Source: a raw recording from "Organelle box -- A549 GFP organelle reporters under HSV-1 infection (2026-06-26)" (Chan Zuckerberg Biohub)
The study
Live A549 human lung adenocarcinoma cells, each well carrying one GFP-tagged organelle marker (NPM1, H2BC21, SLC3A2, ACTB, G3BP1 or CLTA), are left uninfected or infected with mCherry-tagged herpes simplex virus 1 (HSV-1) at MOI 3 and imaged every 3 h.

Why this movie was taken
It is one of 32 infected fields with the CLTA marker (wells B6, C6); 9 uninfected fields (well A6) are the control. The collection records organelle markers with and without infection; this field was not chosen for what it shows. Top left: GFP-CLTA, marking clathrin-coated vesicles, a maximum projection that may not span the cells' whole depth. Top right: label-free phase reconstructed from brightfield, one plane. Bottom left: the virus's mCherry, which reports infected cells, one plane. Bottom right: Hoechst (DNA), one plane. Spinning-disk confocal, 0.352 µm per pixel. There are 7 frames, at 0, 3, 6, 9, 12, 15 and 18 h after virus addition; cells can move, divide or detach unseen between them. Contrast is fixed (gamma 0.7) and the brightest parts can saturate. Bleaching, drift and focus are uncorrected.

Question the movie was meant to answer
Do the clathrin marker, cell shape, nuclei and viral mCherry signal change over 18 h after HSV-1 is added, and if so when and in which cells?

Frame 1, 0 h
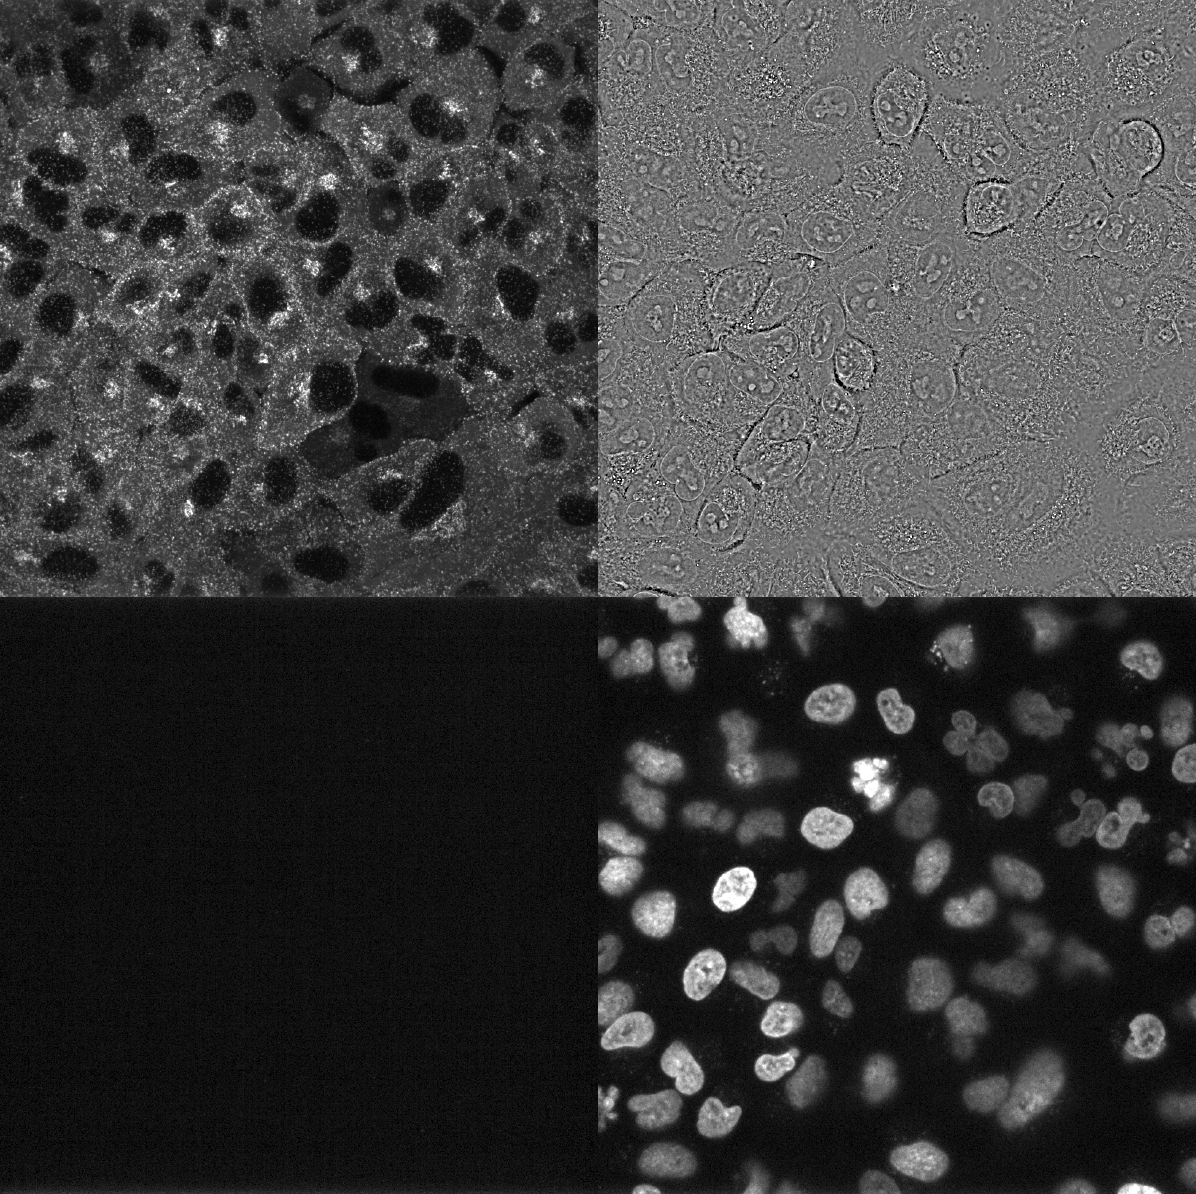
These A549 lung carcinoma cells form a nearly continuous epithelial sheet whose membrane traffic relies on clathrin. Clathrin light chain A, tagged here, binds the heavy chains in coats that bud vesicles from the plasma membrane, the trans-Golgi network and endosomes. The two pools are both visible: GFP-CLTA forms fine puncta throughout the cytoplasm and brighter clusters beside many nuclei, probably trans-Golgi and recycling endosomes, while the nuclei exclude it. A few cells are much dimmer, so expression varies before any viral effect.

HSV-1 is known to deliver its DNA to the nucleus, replicate there, marginate host chromatin and use trans-Golgi and endosomal membranes for its final envelope. The experiment can therefore ask whether clathrin organisation changes alongside the nucleus and cell shape.

At 0 h no cell has mCherry above background, as expected before viral genes are expressed; incoming particles may be too faint to register. Most cells are flat, with distinct nucleoli, and only a few are rounded. Many nuclei are already lobed or split into several bodies, probably reflecting the unstable genome of this tumour line or earlier division errors. One deeply lobed nucleus stains intensely with Hoechst, but it lies in a flat cell with ordinary GFP-CLTA puncta, so it more probably reflects high DNA content or dye uptake than death. These abnormalities are the baseline and cannot be credited to the virus.

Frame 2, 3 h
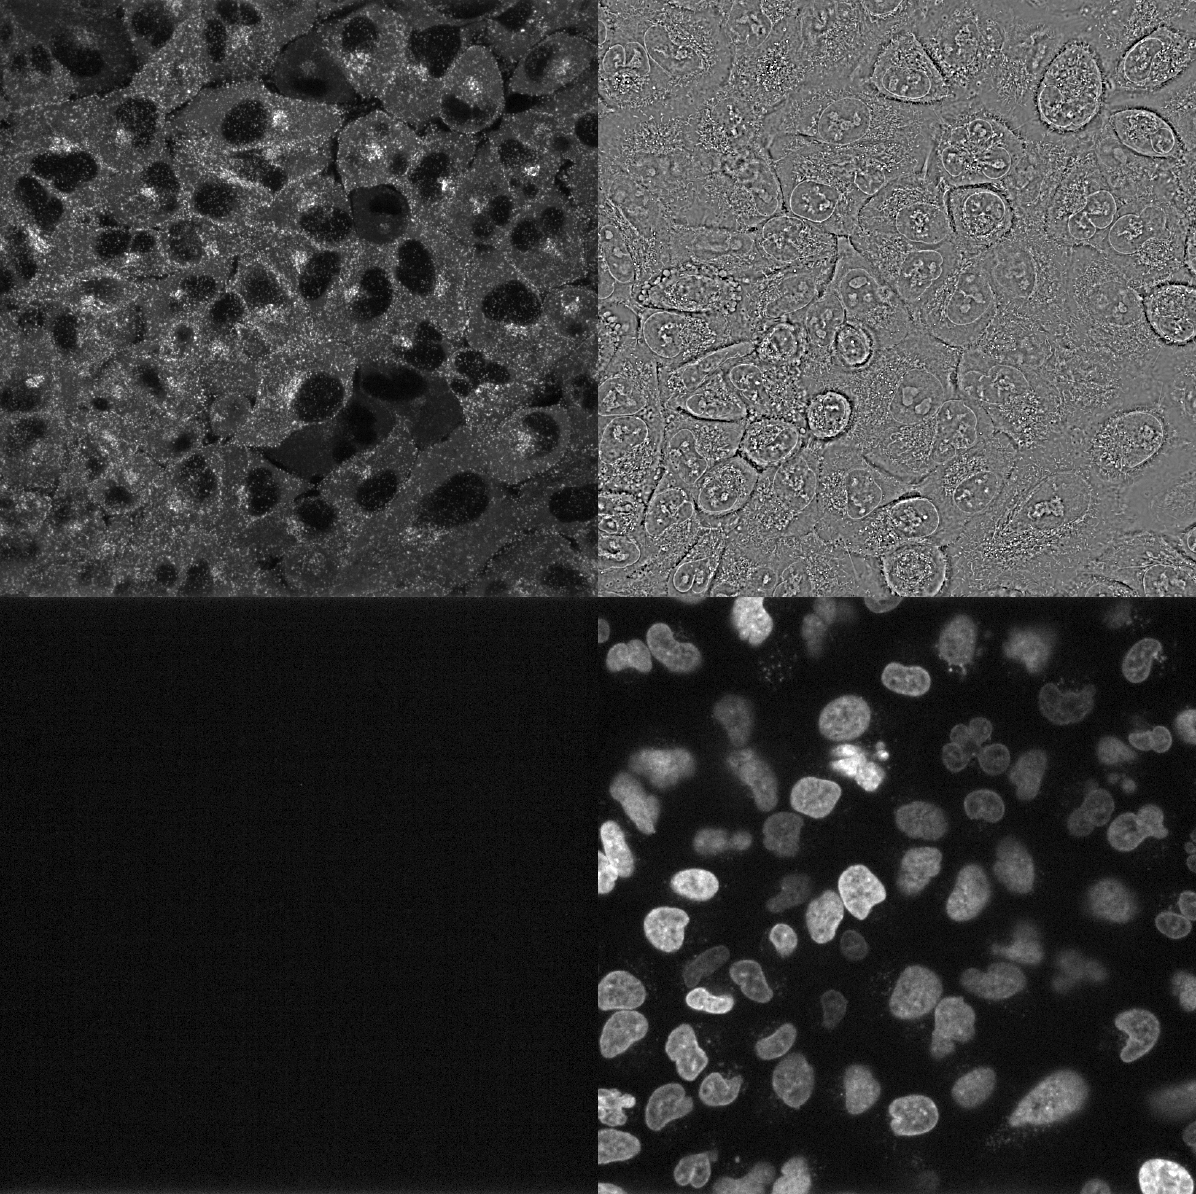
The cells have not yet made detectable viral mCherry 3 h after virus addition. Entry and immediate-early transcription are known to occur within this window, so infection may be under way: the reporter still has to be expressed, fold and mature. Most nuclei keep distinct nucleoli and evenly textured chromatin. Some show crisper rims, but because nuclei look sharper overall, a focus shift explains this better than viral margination of chromatin.

The cells have moved and changed shape within the sheet; more have raised, sharply outlined borders and a few are rounded. This could be an early response to virus, but ordinary motility, handling stress and focus are alternatives: uninfected cells also move and occasionally round in this interval, although the fields compared started less crowded.

GFP-CLTA still marks puncta and juxtanuclear clusters, so coats persist. The puncta are slightly dimmer, by about 5%. Uninfected cells dim by as much or more over the same 3 h, so bleaching, focus or settling after handling explains this better than viral disassembly of coats. The intensely Hoechst-bright, lobed nucleus has changed shape within a cell that stays flat, which argues against that cell dying.

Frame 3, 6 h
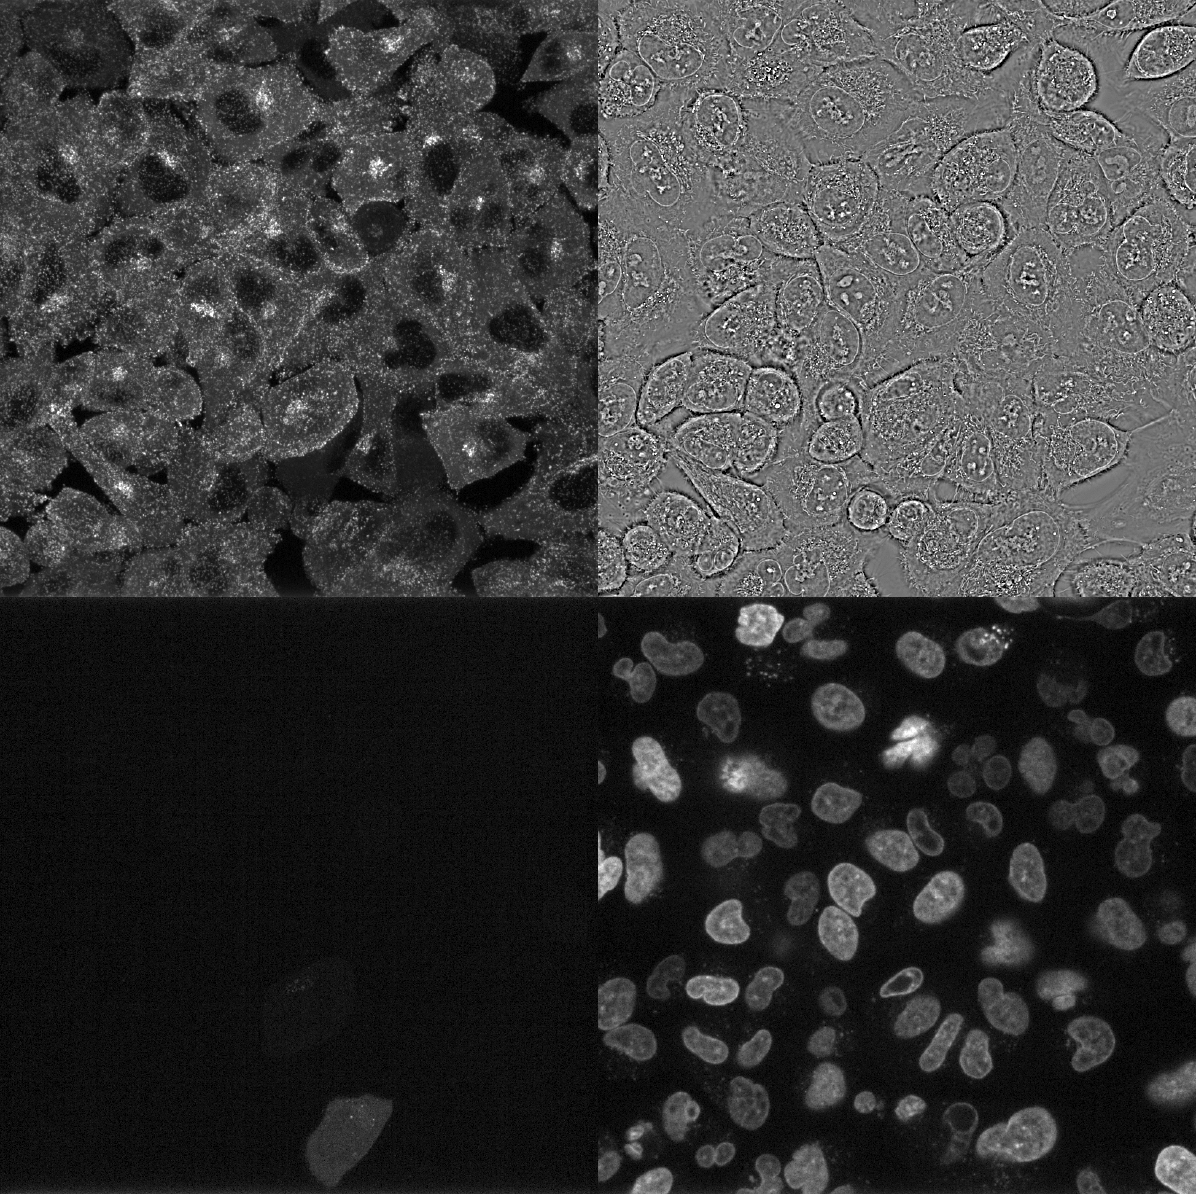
Two cells now clearly express the viral reporter, so infection has reached detectable gene expression between 3 and 6 h. One cell carries mCherry throughout; a larger one nearby is much fainter, with a few puncta over its nucleus, perhaps sites where viral protein gathers. The field is out of step, probably because cells differ in how many genomes they received and how quickly those became active; mCherry-negative cells may still be infected.

Both positive cells contain a nucleus whose DNA forms a rim around a dim interior, unlike the even chromatin typical at 3 h. Known HSV-1 replication compartments push host chromatin outward, and the pairing with mCherry supports that here. Rims are also appearing in mCherry-negative cells: about one measured nucleus in six is now rim-weighted, against about one in thirty at 3 h and none in two uninfected fields at 6 h. Most of these rims are weak, but the difference suggests that nuclear remodelling runs ahead of the reporter in several cells; sharper focus could add to it.

The sheet is loosening: more cells are raised or rounded, and small gaps have opened, including beside negative cells, whereas uninfected cells are filling theirs. GFP-CLTA puncta have about the same density and brightness as at 3 h, so the coated pool is steady at this stage.

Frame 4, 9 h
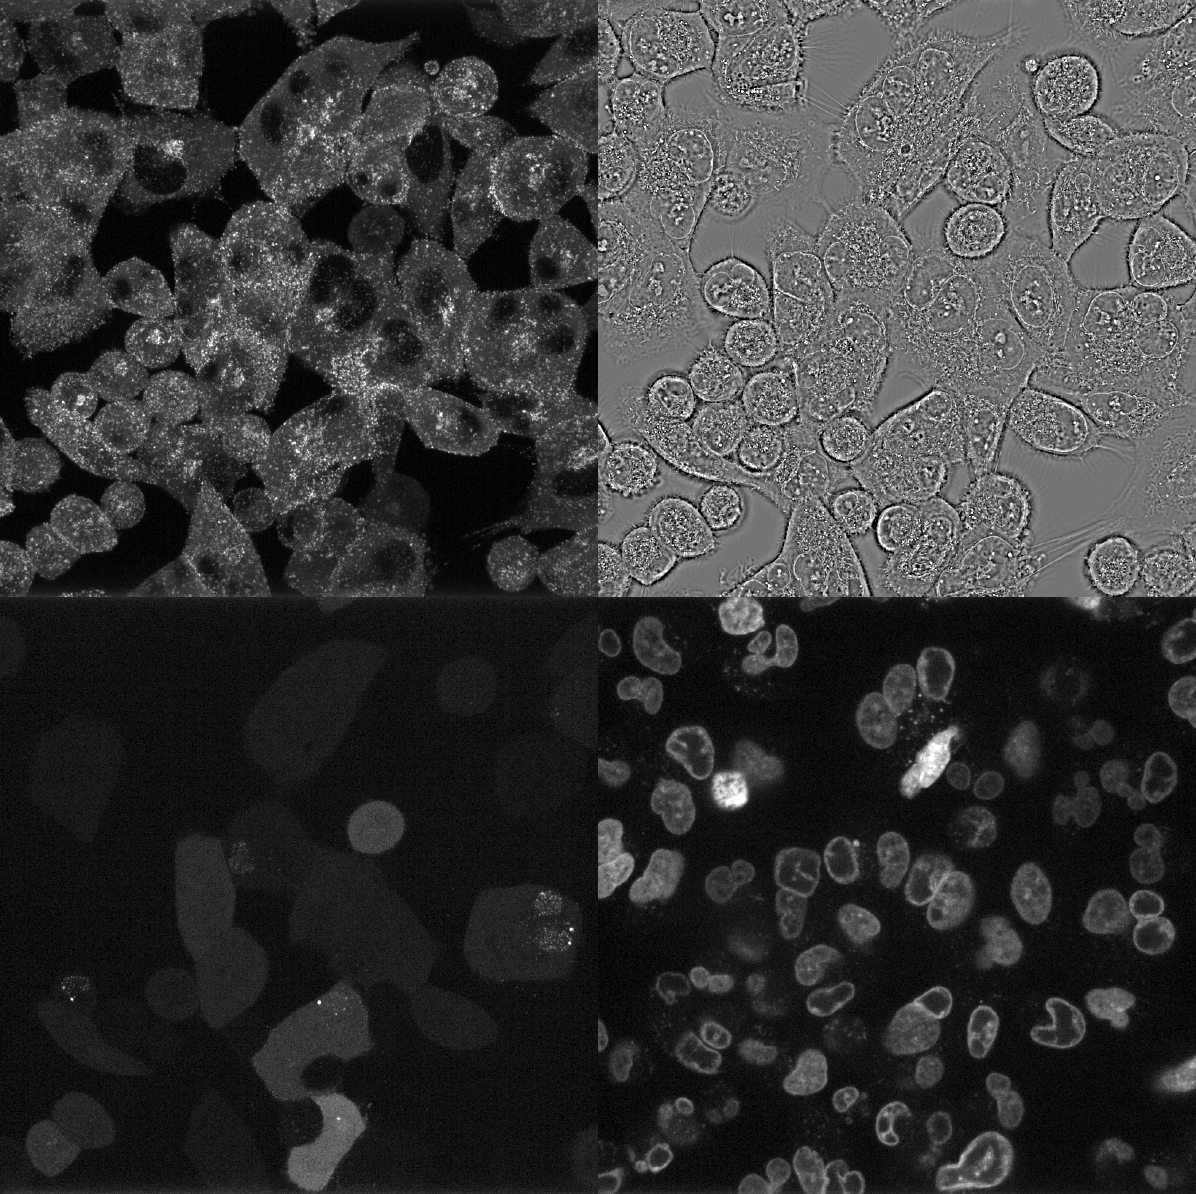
Viral gene expression has spread from two cells to well over a dozen, still out of step. This wave probably comes from the original inoculum, because 9 h leaves little time for progeny to infect neighbours and express the reporter. The first two positive cells are brighter, while a small round cell with little GFP-CLTA went from no mCherry to strong expression.

Host chromatin is now pushed to the rim of many nuclei, often in mCherry-positive cells, which strengthens the replication-compartment reading. Several faint cells have mCherry puncta over such hollow nuclei, probably sites of viral protein accumulation or capsid assembly. Some positive cells seem to contain both hollow and evenly textured nuclei, so replication may advance separately in each nucleus.

The sheet has broken into islands as cells retract and round up, some leaving thin fibres. Rounding includes mCherry-negative cells, so infection below detection or stress remains possible. GFP-CLTA puncta persist, but fewer cells keep one compact juxtanuclear cluster; scattered patches suggest Golgi or endosome dispersal, though rounding also rearranges them.

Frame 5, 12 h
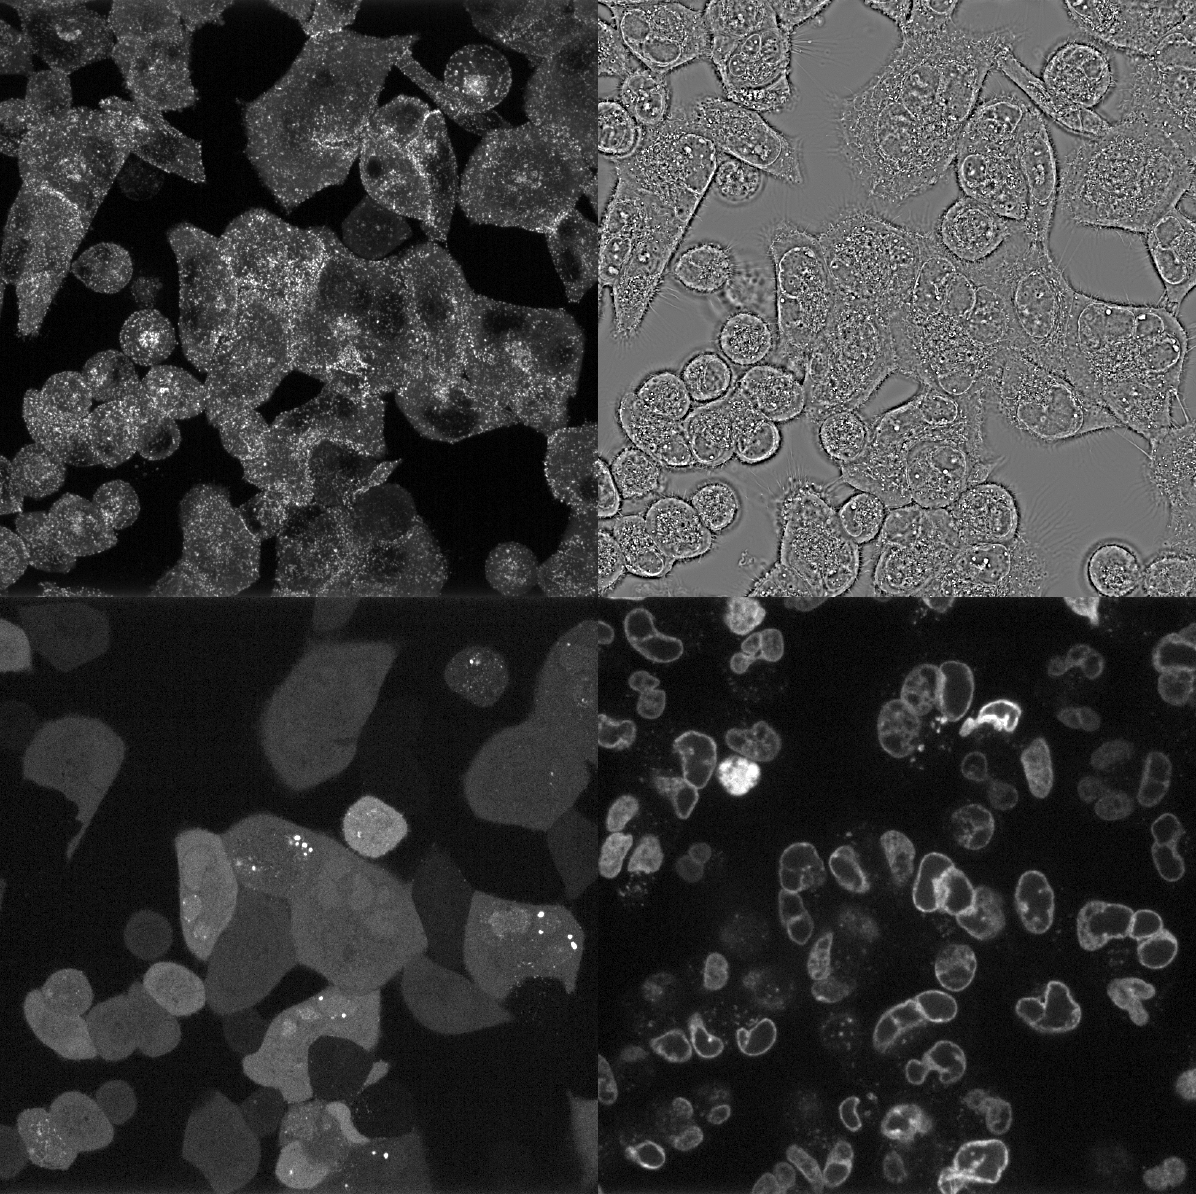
Viral gene expression now reaches most cells, and nearly every cell positive at 9 h has brightened, including the large multinucleate cell in the central island. Much of this still probably comes from the inoculum, though early secondary infection is becoming possible.

Infected nuclei have advanced further: in several mCherry-positive cells DNA is now little more than a thin shell, and viral protein fills some interiors more strongly than the surrounding cytoplasm, as expected if replication compartments are enlarging. In the cell that had fine nuclear puncta at 9 h, fewer, larger bodies now lie at or beside its nuclei, with small puncta near its border. Capsid export is one explanation, and protein aggregation another.

The islands have separated further and some cells have drawn into tapered shapes, yet many strongly infected cells remain spread, so rounding does not simply follow mCherry level. GFP-CLTA coats persist, mostly scattered across large infected cells, while a newly punctate round cell keeps a bright central cluster. Clathrin dispersal therefore varies between cells.

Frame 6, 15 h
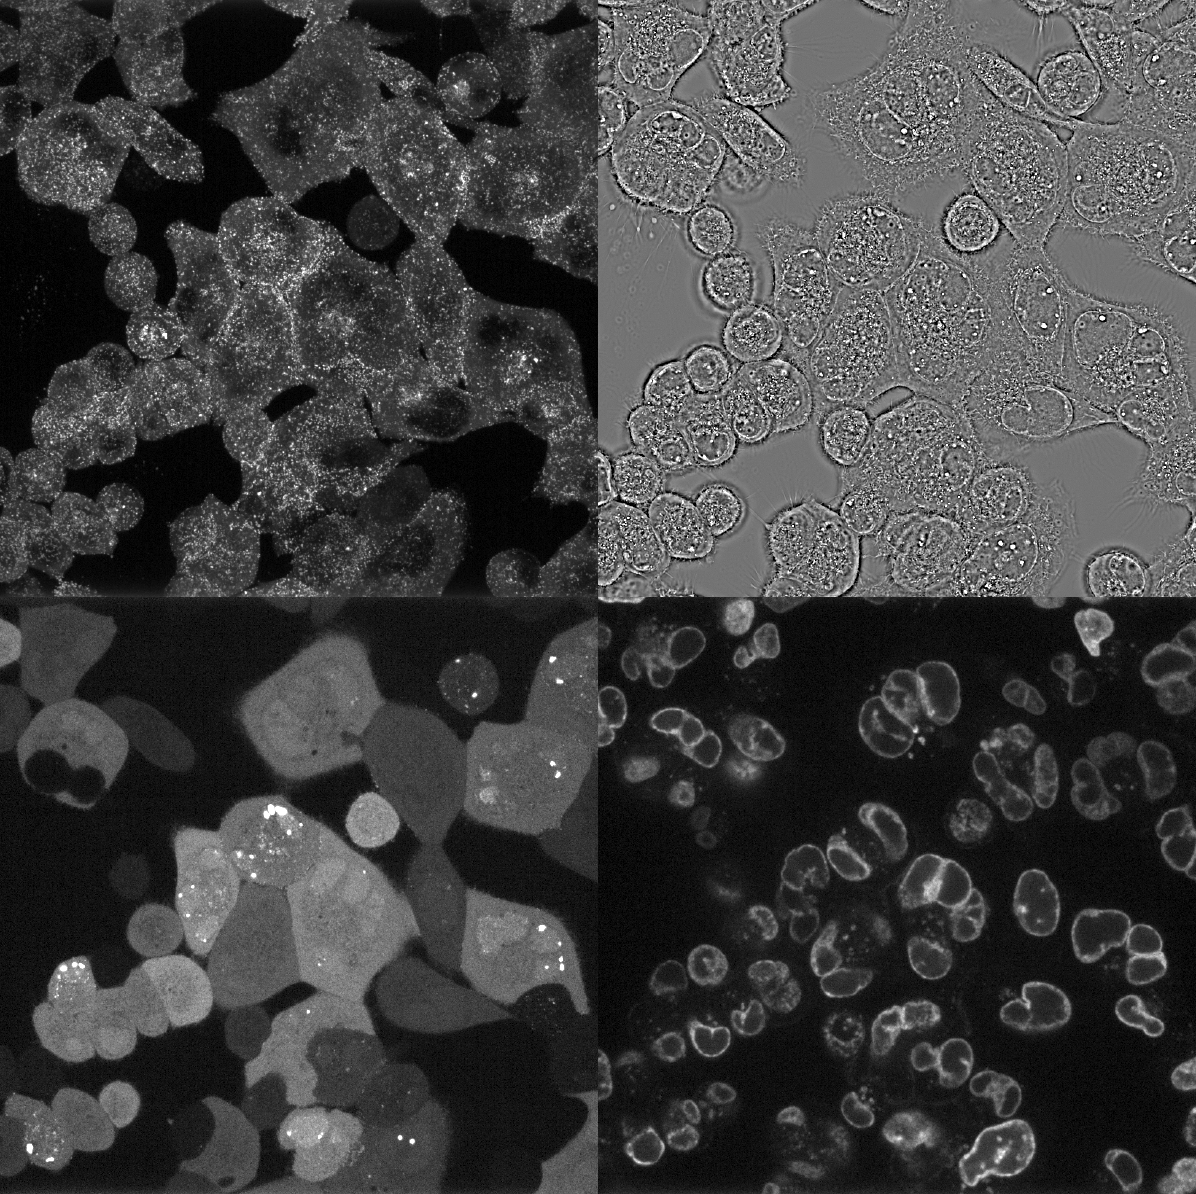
Two neighbours in the upper island have apparently become one infected cell. At 12 h a rounded cell with two small nuclei and a spindle-shaped neighbour were separated by a sharp clathrin-rich border, with almost no mCherry in either. That border is now gone, and a single broad outline with even, moderate mCherry surrounds the spindle cell's long nucleus, the enlarged nuclear pair and another lobed nucleus. Fusion by viral surface glycoproteins is the simplest explanation, though close overlap is hard to exclude in one plane. Clinical HSV-1 isolates rarely form syncytia, but fusing mutants arise easily in culture (PMC13556964).

Viral protein is still accumulating in most infected cells, and assembly or aggregation stands out more. The large bodies in the central island have multiplied and brightened, its elongated neighbour has gained many puncta, and cells that were nearly uniform at 12 h now have them too. These could be capsid clusters on membranes or protein aggregates.

Several nuclei look larger and smoother, with DNA confined to a rim, probably as replication compartments expand. One such nucleus lies in a weakly positive cell, so nuclear remodelling does not follow reporter level. Of the two brightest nuclei, the compact one has left only an out-of-focus haze; the other, already hollow at 12 h, is probably the dimmer lobed nucleus in the merged cell.

Shape change is not one-way: one tapered cell has rounded up around two mCherry-free, DNA-containing bodies, while others re-spread. GFP-CLTA puncta persist. The punctate round cell has lost much of its central cluster, but another rounded cell keeps its own as mCherry rises.

